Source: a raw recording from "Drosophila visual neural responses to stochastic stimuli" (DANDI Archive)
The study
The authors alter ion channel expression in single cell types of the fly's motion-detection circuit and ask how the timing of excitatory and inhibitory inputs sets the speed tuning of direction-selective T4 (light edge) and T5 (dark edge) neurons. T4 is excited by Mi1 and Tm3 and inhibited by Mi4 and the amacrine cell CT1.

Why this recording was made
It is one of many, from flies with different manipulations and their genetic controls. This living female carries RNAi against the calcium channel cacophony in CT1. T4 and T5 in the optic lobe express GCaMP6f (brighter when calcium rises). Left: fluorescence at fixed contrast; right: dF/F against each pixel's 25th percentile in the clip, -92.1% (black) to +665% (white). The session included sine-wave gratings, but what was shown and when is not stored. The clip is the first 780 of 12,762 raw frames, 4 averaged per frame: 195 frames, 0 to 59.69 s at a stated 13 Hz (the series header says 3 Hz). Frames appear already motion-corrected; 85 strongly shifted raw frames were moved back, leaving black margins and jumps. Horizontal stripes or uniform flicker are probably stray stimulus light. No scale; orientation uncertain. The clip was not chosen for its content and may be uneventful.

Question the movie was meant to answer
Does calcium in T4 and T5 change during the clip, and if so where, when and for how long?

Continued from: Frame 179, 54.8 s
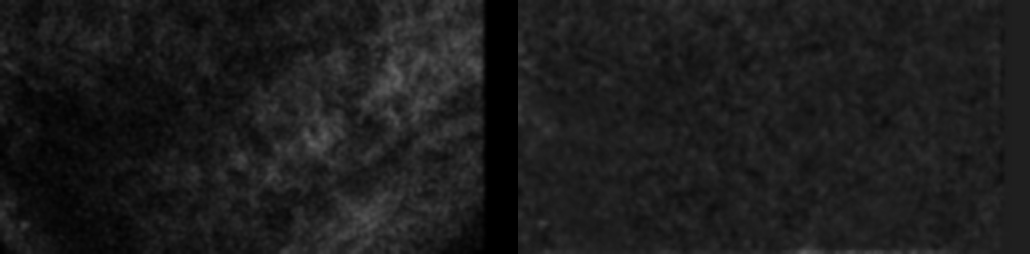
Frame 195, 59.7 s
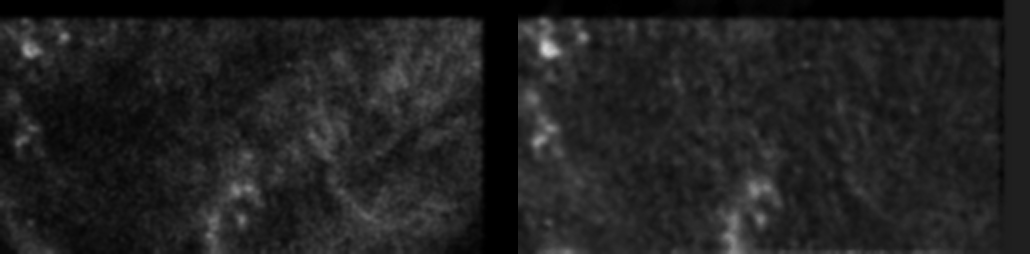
T4 and T5 begin a fourth burst of calcium activity after staying near baseline through 56.9 s. The dim neuropil's lower patch is first, faint at 57.2 s and several-fold stronger by 57.8 s, together with the lower-corner band. Activity then passes toward the brighter neuropil: neurites on that side light up by 58.8 s, and by 59.7 s the original core has cleared while a smaller, bouton-like group ahead remains active. This matches the lower patch's first advance, so similar motion probably drives it.

The upper group flares later, by 58.5 s, and holds its place until 59.4 s; at 59.7 s activity has stepped to varicosities farther out along the edge of view. With the middle arbors still weak, this does not look like one coherent front. It closely resembles the activity at 9.8 to 10.8 s, when the same lower patch and upper group led the first inward wavefront, and the same winding process again appears in the brighter neuropil. A stimulus cycle of about 48 s may therefore be starting over.

Realignment from 57.5 s may exaggerate that rise, but the response began earlier and later recruitment exceeds tissue drift. The clip ends mid-response; stimulus timing and the CT1 knockdown's effect remain unresolved.

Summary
T4 and T5 compute local motion by combining excitation with offset inhibition, for both partly from the GABAergic amacrine cell CT1 (for T5, PMC12548851); calcium in their neurites reports the result. Here that calcium rose in local, travelling episodes separated by quiet. After one neurite's brief response (0.6 to 3 s), patches became active at about 9 s and a front crossed the dim neuropil toward the brighter neuropil from 11.1 s, fading by 13.5 s; bouton-like terminals followed from 12.9 s and stayed active in turn to about 22 s. A second inward front (23.4 to 26 s) was again followed by terminals (26.5 s). Then the order reversed: terminals led (32.6 s) and activity ran out through the dim neuropil to its outer edge (36.0 s); the same reversed order returned, more weakly, from 44.9 to 48.3 s. A further burst, resembling the one at 9 to 11 s, was unfinished at 59.7 s. Five other flies, three of them genetic controls, were active at closely matching times, so a shared visual stimulus, probably moving one way twice and then back twice, very likely drives this. The CT1 knockdown is not needed for it, and the knockdown's effect on speed tuning cannot be read here.

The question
Yes: T4/T5 calcium changes, repeatedly and locally, but the movie answers only partly. Activity occupies about 0.6 to 3 s (one neurite), 9 to 28 s, 32.6 to 38.5 s with small terminal events to about 41 s, 44.9 to 51 s and 57.2 to at least 59.7 s. Individual sites are often active for about 0.3 to 2 s, with some tails or repeats of several seconds. The 0.0 s frame shows baseline; 12.9 s shows the fading dim-neuropil front, 33.2 s the terminals, 36.0 s the outer neurites and 59.7 s renewed activity in the lower patch and outer varicosities. Realignment and focus changes blur some onsets and ends. Durations assume 13 Hz; at the header's 3 Hz they would be about four times longer. Cell type, layer and stimulus remain unassigned.

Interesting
First, activity swept one way at about 11 to 14 s and 23 to 27 s, and the opposite way at 33 to 36 s and 45 to 49 s. The other flies reversed too: all five at 33 to 36 s, and most in the other sweeps. Background fluorescence in the darkest tissue was raised after the first and third sweeps and fell back after the second and fourth in all six flies. If that is stray screen light, light edges (T4) and dark edges (T5) probably alternated in each direction. I am fairly sure of the shared timing and reversal, unsure of the edges. The stimulus log would settle it.

Second, dim neuropil led the terminals when activity moved inward and followed them when it moved outward. They may represent successive parts of visual space, or layers with different preferences. Confidence is moderate; mapping receptive fields with small moving bars and identifying layers anatomically would help. Within the outward sweep, some neurites briefly stepped inward (33.8 to 34.8 s), so local steps need not show the stimulus direction.

Third, some sites stayed active for seconds: terminals at 16 to 22 s, outer neurites that rebounded at 37 to 38 s, and a shaft that faded from 48.3 to 51.1 s, while others halved within 0.3 s. Continuing input, perhaps through weakened inhibition, large calcium loads or focus changes could do this. Confidence is low. Faster volumetric imaging with a logged stimulus, in knockdown and control flies, would separate these.

